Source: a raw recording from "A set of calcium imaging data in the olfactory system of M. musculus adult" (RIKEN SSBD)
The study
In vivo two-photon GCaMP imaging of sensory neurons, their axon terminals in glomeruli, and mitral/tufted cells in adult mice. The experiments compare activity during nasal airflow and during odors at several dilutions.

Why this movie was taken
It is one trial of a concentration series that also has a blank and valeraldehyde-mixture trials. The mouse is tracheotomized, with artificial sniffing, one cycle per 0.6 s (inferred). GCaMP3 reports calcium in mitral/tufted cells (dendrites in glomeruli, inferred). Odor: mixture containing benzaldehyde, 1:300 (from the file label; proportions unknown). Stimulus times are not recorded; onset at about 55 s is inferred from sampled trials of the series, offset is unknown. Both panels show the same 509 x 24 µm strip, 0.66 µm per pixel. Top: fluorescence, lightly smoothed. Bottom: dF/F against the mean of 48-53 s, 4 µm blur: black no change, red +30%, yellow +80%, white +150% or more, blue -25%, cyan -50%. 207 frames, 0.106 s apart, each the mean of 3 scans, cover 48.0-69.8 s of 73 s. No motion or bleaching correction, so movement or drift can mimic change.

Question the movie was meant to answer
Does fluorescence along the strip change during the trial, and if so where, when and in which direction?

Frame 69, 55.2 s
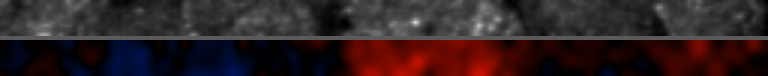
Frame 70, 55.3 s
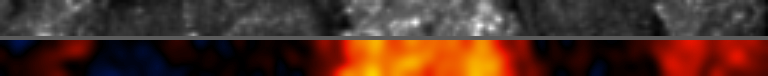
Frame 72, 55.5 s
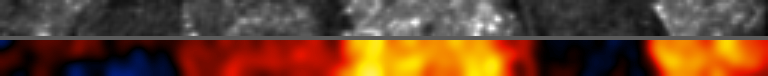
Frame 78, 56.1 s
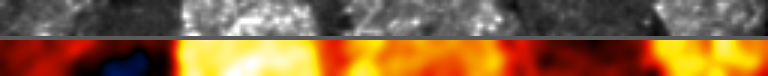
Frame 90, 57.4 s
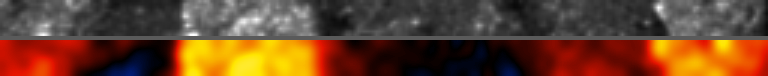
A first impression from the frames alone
Central glomerulus switches from strong excitation to below-baseline calcium with loss of sniff locking, then is released while the late responder is still strongly active. Seen: tufts reach about 80% at 55.8 s, are back at baseline by 57.4 s, lie below their mean across the territory from about 57.9 to 62.2 s with almost no sniff pulse, and return to baseline or above by 62.4-62.9 s. The fall starts as the late responder peaks (56.4-56.8 s), which suggests lateral inhibition from it. The release comes while the late responder is still near 85%, so late-responder activity alone cannot explain the suppression. The far end finishes its drop just before the release, so a shared change in odor, local inhibition driven by this glomerulus's own input, or adapted axons that also lost airflow drive fit better. Inference: odor may be needed to maintain the silence.

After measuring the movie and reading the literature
Strong odor silences one glomerulus for seconds
In one mouse, a smell-processing unit that responds early to odor went quiet within about two seconds in all three strong-odor trials, lost even its normal response to plain airflow for about four to five seconds, and recovered soon after the odor seemed to end; this did not happen during a weaker odor (one trial) or with no odor (one trial).

Not tested first: sensory input was not imaged, no inhibition was blocked, valve times are unknown, axial motion has no reference, and there is one trial per condition in one mouse. The cause is therefore inferred.

A mouse glomerulus gathers axons of one receptor type and passes their signal to mitral and tufted cells. Here airflow alone gives a small calcium pulse with each 0.6 s artificial sniff. The first reader saw the central glomerulus respond, go quiet, lose its pulse and recover.

The pixels confirm this. Fluorescence peaks at +173% at 55.84 s, is near baseline by 57.4 s and settles at -16 to -19%, lower than typical pre-odor troughs. Sniff amplitude falls from 0.09 to 0.008 and returns to 0.133 after an abrupt release at 62.3 s. All 30 sub-blocks are below baseline. The late responder keeps pulsing, lateral shift is zero and no pixels are clipped. Averaging three scans cannot erase a pulse in one territory and keep it in the next.

It repeats in 3 of 3 strong-odor trials with two mixtures (floors -0.18, -0.17, -0.19). It is absent during odor in the one weak trial, where pulses ride at about +50%, and in the one blank. The weak trial lies between silent ones, so drift is not the reason.

The late responder alone is a poor explanation. At matched activity the central glomerulus is silent in strong odor and active in weak odor, and in the main trial it is released with the late responder at +156%. The overlap in activity is limited, so a threshold effect remains possible. Release comes about 0.6 to 1.7 s after other glomeruli drop, consistent with odor maintaining the silence.

Evidence against a simple story must be stated. A dip and rebound follow weak odor, and a large rebound follows Val 1:300. The far-left glomerulus also falls below baseline and nearly loses its pulse, but after the central one has recovered, and for many seconds. So loss of locking is neither unique nor always bound to odor.

I narrowly favour adaptation or spike failure of the glomerulus's own sensory neurons (about 45%), supported by published glutamate imaging (PMC8059884). Bulb inhibition is close behind (about 38%; PMC11908152). Imaging axon terminals with dendrites would decide.

High-concentration adaptation is known, so this is a new case of a known kind. What remains possibly new, for this one glomerulus, is complete loss of airflow locking to a flat floor with release near odor end. The source paper could not be read; the file name suggests Figure 6 or S6 may plot it.

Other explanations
1. Inhibition inside the glomerulus, or from many unseen glomeruli, recruited by strong odor: about 38%. For: published model and M/T imaging attribute smaller responses of sensitive glomeruli to such inhibition (PMC11908152); dip and rebound at 1:2700; A's long suppression. Against: must remove all airflow drive to one floor while neighbours stay excited.
2. Lateral inhibition from the visible late responder alone: about 6%. For: C rises as D falls; C is stronger in the strong trials (cycle means 1.5-2.0 against 1.1 at 59.5-61.4 s), so a threshold effect is not fully excluded. Against: with C at 0.9-1.3, D is -0.17 and -0.19 in strong odor (3 and 10 frames) but +0.56 at 1:2700 (35 frames); with C at 1.3-1.7, -0.18, -0.18, -0.19 against +0.71 (6 frames, early). In the main trial D pulses again while C is +156%. F alone fails as well: D is silent with F from about 0.06 to 2.3.
3. Depolarization block of the M/T cells: about 6%. Against: would be expected to keep dendritic calcium up (inference).
4. Receptor-level suppression by a mixture component: about 3%. Against: strong initial excitation, two mixtures. Mixture contents unknown.
5. Motion, focus, bleaching, clipping or airflow failure: about 2%. Against: zero lateral shift, r 0.95-0.97, sharp territorial border, abrupt release, no clipping, C still locked. Axial motion untested.
RAW-DATA HANDLING: 3-scan averaging (0.106 s) samples a 0.6 s sniff about six times, so it cannot abolish the pulse in D while C keeps it. Light smoothing cannot either. Choice of baseline sets the sign, but the floor is also below typical pre-odor troughs. The projection is one plane; the excerpt ends at 69.8 of 73 s, after release, so late recovery is cut.

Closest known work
PMC8059884 (opened, passages read): nearest. Same: inhalation-following responses become highly adapting at higher concentration in many glomerulus-odor pairs; biphasic excitation-suppression in 26 of 748 pairs (3.5%); suppressed M/T calcium usually matched by suppressed glutamate. Left as new: loss of airflow locking to a flat floor below baseline, and abrupt release near odor end, not found in the passages read.
PMC11908152 (opened, passages): sensitive M/T glomeruli respond less at higher concentration, attributed to inhibition; stated not to be rapid adaptation, whereas ours is a within-trial switch.
PMC8474650 (opened, passages): M/T output adapts more than input; on/off responses 28/500, polarity change with repeated odor 18/500. Repeated pulses, not within-odor silence.
PMC6045664 (opened, passages): proposes that strong odor stops sensory-neuron spiking by sodium-channel inactivation via Ano2. Mechanistic precedent.
PMC7335155 (opened, passages): mixture antagonism in sensory axons; bears on rival 4.
PMC6597857 (opened, passages): inhalation-linked suppression by odor and by clean air in M/T cells; phasic.
PMC4585128 (abstract only): habituation after 30 s odor, reduced peripheral input.
Lecoq et al. 2009 (cited in PMC8059884, not opened, not returned by): by its title, as I recall it, peripheral adaptation at high odor concentration; probably a key precedent.

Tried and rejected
- Late responder or far end alone: disfavoured by matched-activity comparison; a threshold effect of the late responder remains possible.
- Lateral motion: none in the main trial, at most about 0.4-0.6 um elsewhere, mostly after release. First registration attempt failed on a function argument and was redone.
- Airflow failure: rejected, C still pulses. Clipping at black: rejected.
- Trial-order drift: rejected for the switch. Baseline brightness of D varies (58, 43.5, 51.5, 36.9, 36.9), unexplained. The floor is common only as a fraction: raw 35.9, 30.7, 29.9.
- Blank: slow changes of about -10 to +13% in D and single weak cycles, but never more than 1 flat cycle in a row.
- 'Unique to D and strictly odor-bound': rejected as a general rule by glomerulus A.
- 'Flat run' measure also marks 3 early cycles in B (Val 1:300) and 3 in A (main), so only the longer runs in D stand out.
- A strip-wide change detector gave truncated output and was replaced by step times. The last search was refused.

